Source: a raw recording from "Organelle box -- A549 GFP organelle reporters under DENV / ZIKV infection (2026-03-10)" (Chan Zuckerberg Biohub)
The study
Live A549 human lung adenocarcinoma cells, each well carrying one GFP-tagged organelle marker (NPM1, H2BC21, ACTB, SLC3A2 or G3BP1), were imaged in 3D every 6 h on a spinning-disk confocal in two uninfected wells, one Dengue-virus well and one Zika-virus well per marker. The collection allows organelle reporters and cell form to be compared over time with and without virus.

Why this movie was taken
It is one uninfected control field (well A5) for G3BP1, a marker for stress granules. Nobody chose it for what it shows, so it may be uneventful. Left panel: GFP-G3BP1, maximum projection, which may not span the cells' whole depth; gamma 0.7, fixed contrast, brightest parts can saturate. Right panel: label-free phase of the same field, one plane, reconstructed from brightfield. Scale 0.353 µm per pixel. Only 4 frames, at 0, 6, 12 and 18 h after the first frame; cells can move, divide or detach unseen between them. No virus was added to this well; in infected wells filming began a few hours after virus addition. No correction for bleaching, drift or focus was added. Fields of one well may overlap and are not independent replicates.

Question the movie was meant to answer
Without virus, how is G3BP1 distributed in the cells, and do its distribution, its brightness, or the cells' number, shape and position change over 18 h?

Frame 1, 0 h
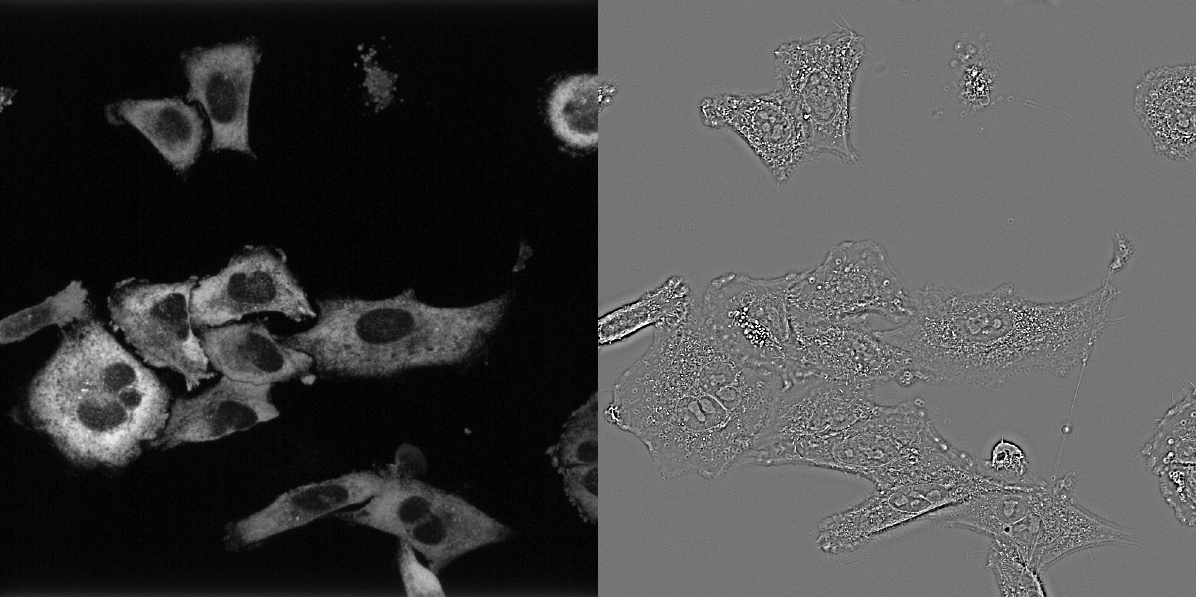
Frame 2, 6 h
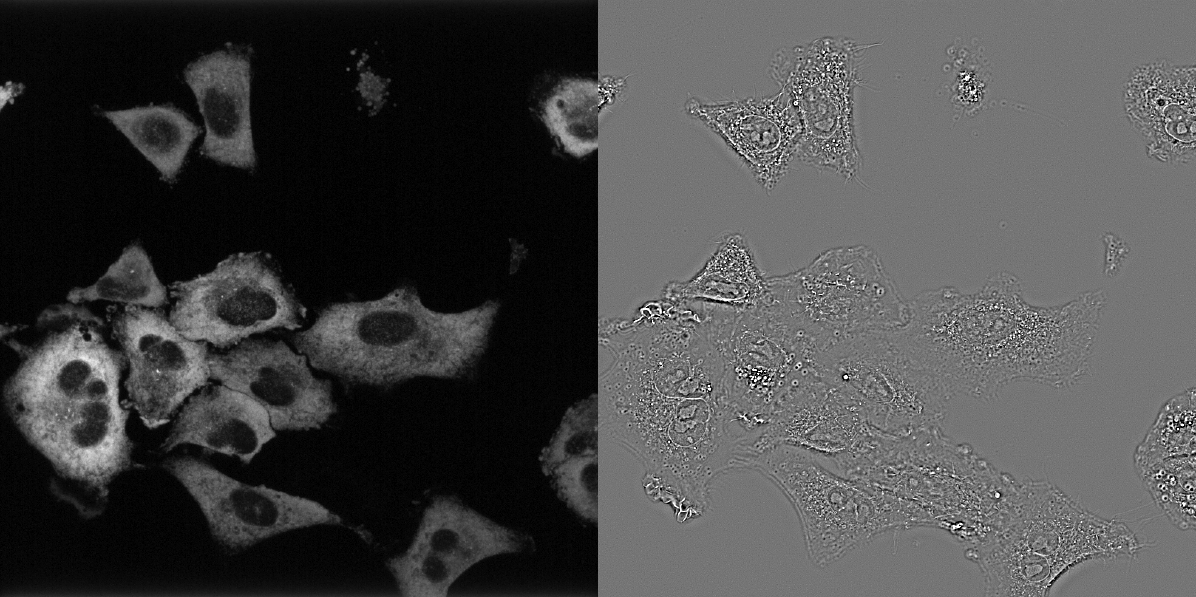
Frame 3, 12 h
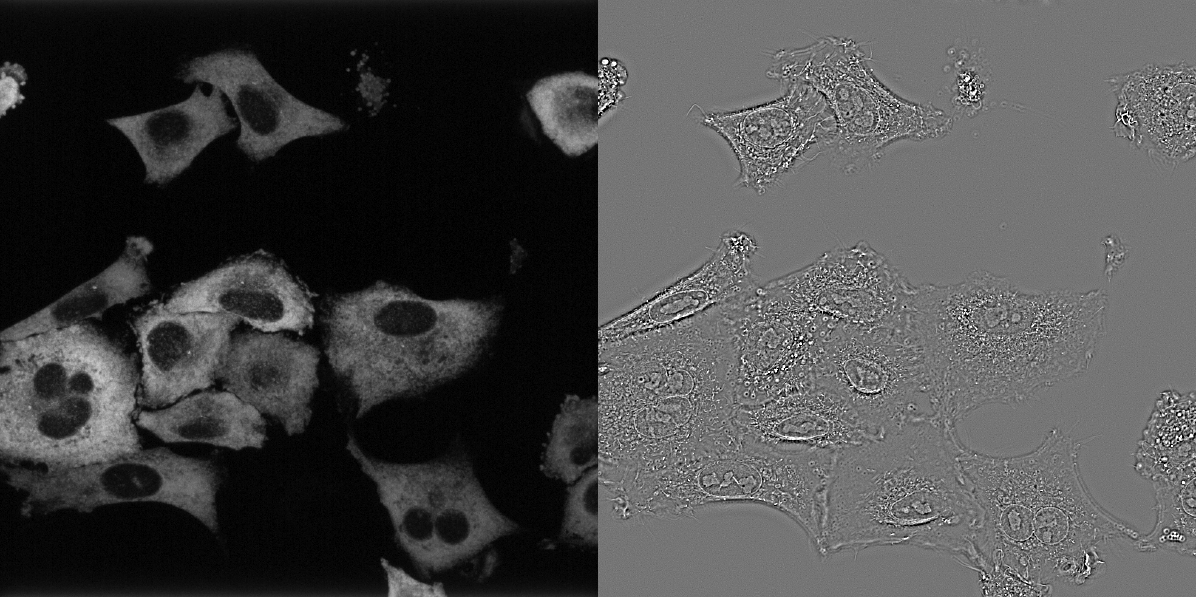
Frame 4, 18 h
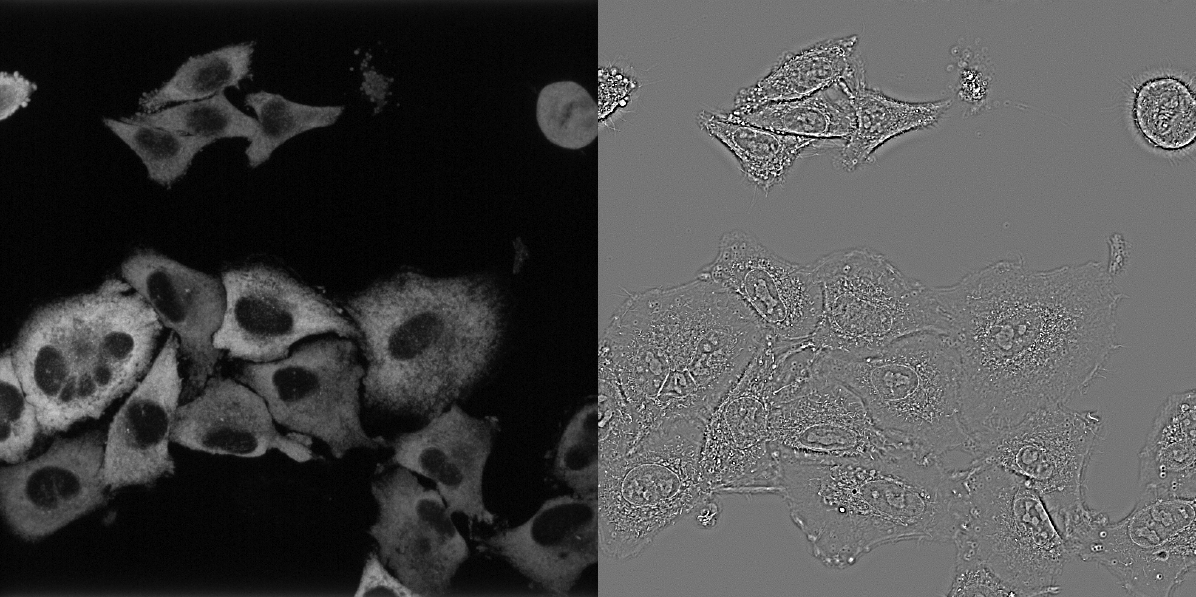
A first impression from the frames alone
A multinucleate cell goes from three to about five unequal nuclei, now arranged in an arc around a shared cytoplasmic centre. Frames: three nuclear shadows persist at 0, 6 and 12 h. At 18 h about five unequal ones curve around a finer-textured, slightly darker cytoplasmic zone, and a second equally bright cell with at least two nuclei lies beside it. Established: multipolar or failed mitosis in polyploid cells can scatter chromosomes into several nuclei, and nuclei of multinucleate cells can be drawn toward clustered centrosomes. Inference: the cell entered and left an abnormal mitosis within 6 h, perhaps with partial cytokinesis that produced the second bright cell. Lobulation of existing nuclei, or an immigrant neighbour, remains possible.

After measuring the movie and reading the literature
Three-nucleus cell shows about five nuclei later
In an uninfected lung cancer culture, one large cell has three nuclear shadows for 12 hours and about five at 18 hours, perhaps after an unseen faulty division, though reshaping of its nuclei without division is not excluded.

What is not tested comes first: no mitosis, DNA, z-stack or nuclear bridge is visible in these files, so the cause rests on inference from one cell.

That cell, the brightest in this uninfected field, has three nuclear shadows at 0, 6 and 12 h and about five unequal ones at 18 h. Seedless counting recovers three, three and three, then the five plus the dim cytoplasmic zone, at one setting; stricter settings give four or fewer at 18 h. Areas are 146, 58 and 199 µm² at 12 h and 153, 36, 43, 44 and 96 at 18 h. Gaps at 18 h are as strong as at 12 h but no stronger. A maximum projection of G3BP1 exclusion could make joined lobes look like separate nuclei. The arc is not new at 18 h: the three nuclei already curved around a dimmer zone at 0 and 6 h.

I favour an abnormal mitosis at about 60%. Nuclear area had risen from 264 to 402 µm², as it also rose in two cells that then divided. A bright neighbour appears at the edge in the same interval. A binucleate cell in the same field is replaced, in the same interval, by two adjoining cells with paired or elongated shadows, and another uninfected field has one similar event. These show that such outcomes are plausible here, not that this cell took that route.

Several measurements count against it. The cell keeps 0.92 of its nuclear area; four ordinary daughters averaged 0.57 of their mothers and one binucleate daughter about 0.75-0.81. Its cell area is not clearly halved. Two undivided nuclei varied by about 0.92-0.96 and 1.22-1.23 over 12-18 h, so area ratios decide little either way. Lobulation without mitosis, at about 30%, explains the conserved area, and the five areas can be grouped back into three, after the fact. A nuclear shadow elsewhere changed from two lobes to one within 6 h. Mitosis without cytokinesis gets 7% and mistaken identity 3%.

Cells with several or lobed shadows occur in 3 of 3 other uninfected fields and in both infected fields opened, so this is ordinary here. No paper accompanies the record. The nearest paper I opened, PMC2851613, already shows mitosis adding micronuclei, multipolar division leaving multinucleated cells, and interphase budding; PMC9957731 shows nuclear number rising by endomitosis. What remains is one untreated A549 example whose route was not seen.

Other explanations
1. Lobulation or splitting of the existing nuclei without mitosis: about 30%.
For: area nearly conserved (0.92). In arc order the five can be summed to the earlier three: 153+36=189 (was 199), 43 (was 58), 44+96=140 (was 146), a grouping made after the fact. Gaps are no clearer than at 12 h, and the count falls to 4 or fewer at stricter settings. Elsewhere a two-lobed shadow became one rounded shadow within 6 h with no added cell visible nearby, and lobe counts in another pair varied. 
Against: it leaves the matching neighbour unexplained.

2. Mitosis or endomitosis without cytokinesis, neighbour an immigrant: about 7%.
For: most nuclear area stays in one cell. 
Against: the neighbour matches and adjoins it.

3. Wrong identity, the original having left or fused: about 3%.
For: 6 h gaps, and the edge cell has at least two nuclei. 
Against: no other bright large cell was in view at 12 h to become the five-profile cell.

4. Drift, focus, display or saturation making a false change: below 1% for the change in pattern. Projection is a different matter: overlap of lobes in a maximum projection could make joined lobes look separate or hide a nucleus, so it could produce the exact count.

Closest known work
Nearest: PMC2851613 (opened in passages), HeLa H2B-GFP time-lapse with hydroxyurea. Micronucleated cells entering mitosis often produce additional micronuclei; multipolar mitoses with incomplete cytokinesis generate multinucleated cells (29/39 tripolar, 16/16 tetrapolar); 10/27 multinucleated cells reached the next mitosis. Buds also arise in interphase, which supports the rival. Same: outcome and both routes. Differs: HeLa, drug stress, labelled DNA, dense time-lapse. What is left as new: only an untreated A549 reporter example, with the route unseen.

PMC9957731 (opened in passages): polyploid giant ovarian cancer cells; multipolar endomitosis of a multinucleated cell gave at least six nuclei; nuclear fragmentation also described. Differs: organoids, long imaging.

PMC6199859 (opened in passages): staurosporine gives polynucleated A549 giant cells, a significant fraction in treated but not untreated cultures. Differs: drug, and no nucleus-by-nucleus count through division in the passages read.

PMC13325660 (not opened; abstract opening): viable spontaneous multipolar mitosis giving polyploid or chromosomally variable progeny.

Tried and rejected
- Fixed global thresholds merged neighbouring nuclei and lost the 12 h profiles; replaced by seeded segmentation.
- First cell outlines excluded or merged parts of cells; a manual-marker watershed worked for the target, but its calibration on another field's division failed and is not used.
- Control nuclei in a check failed at 18 h (first) and 0 h (second). A check supplied two 12-18 h controls, one of which was itself variable; the right-hand cell still failed at 18 h.
- Distance-transform counts failed at 0 and 6 h (whole box filled) and over-split at 18 h.
- In a check thresholding merged touching nuclei and missed the lower daughter; its pair was judged by eye.
- Overlap with well A5 field 8: no obvious shared cells by eye, so the neighbour's earlier position is untested.
- Integrated max-projection GFP does not measure volume and was not used to decide.

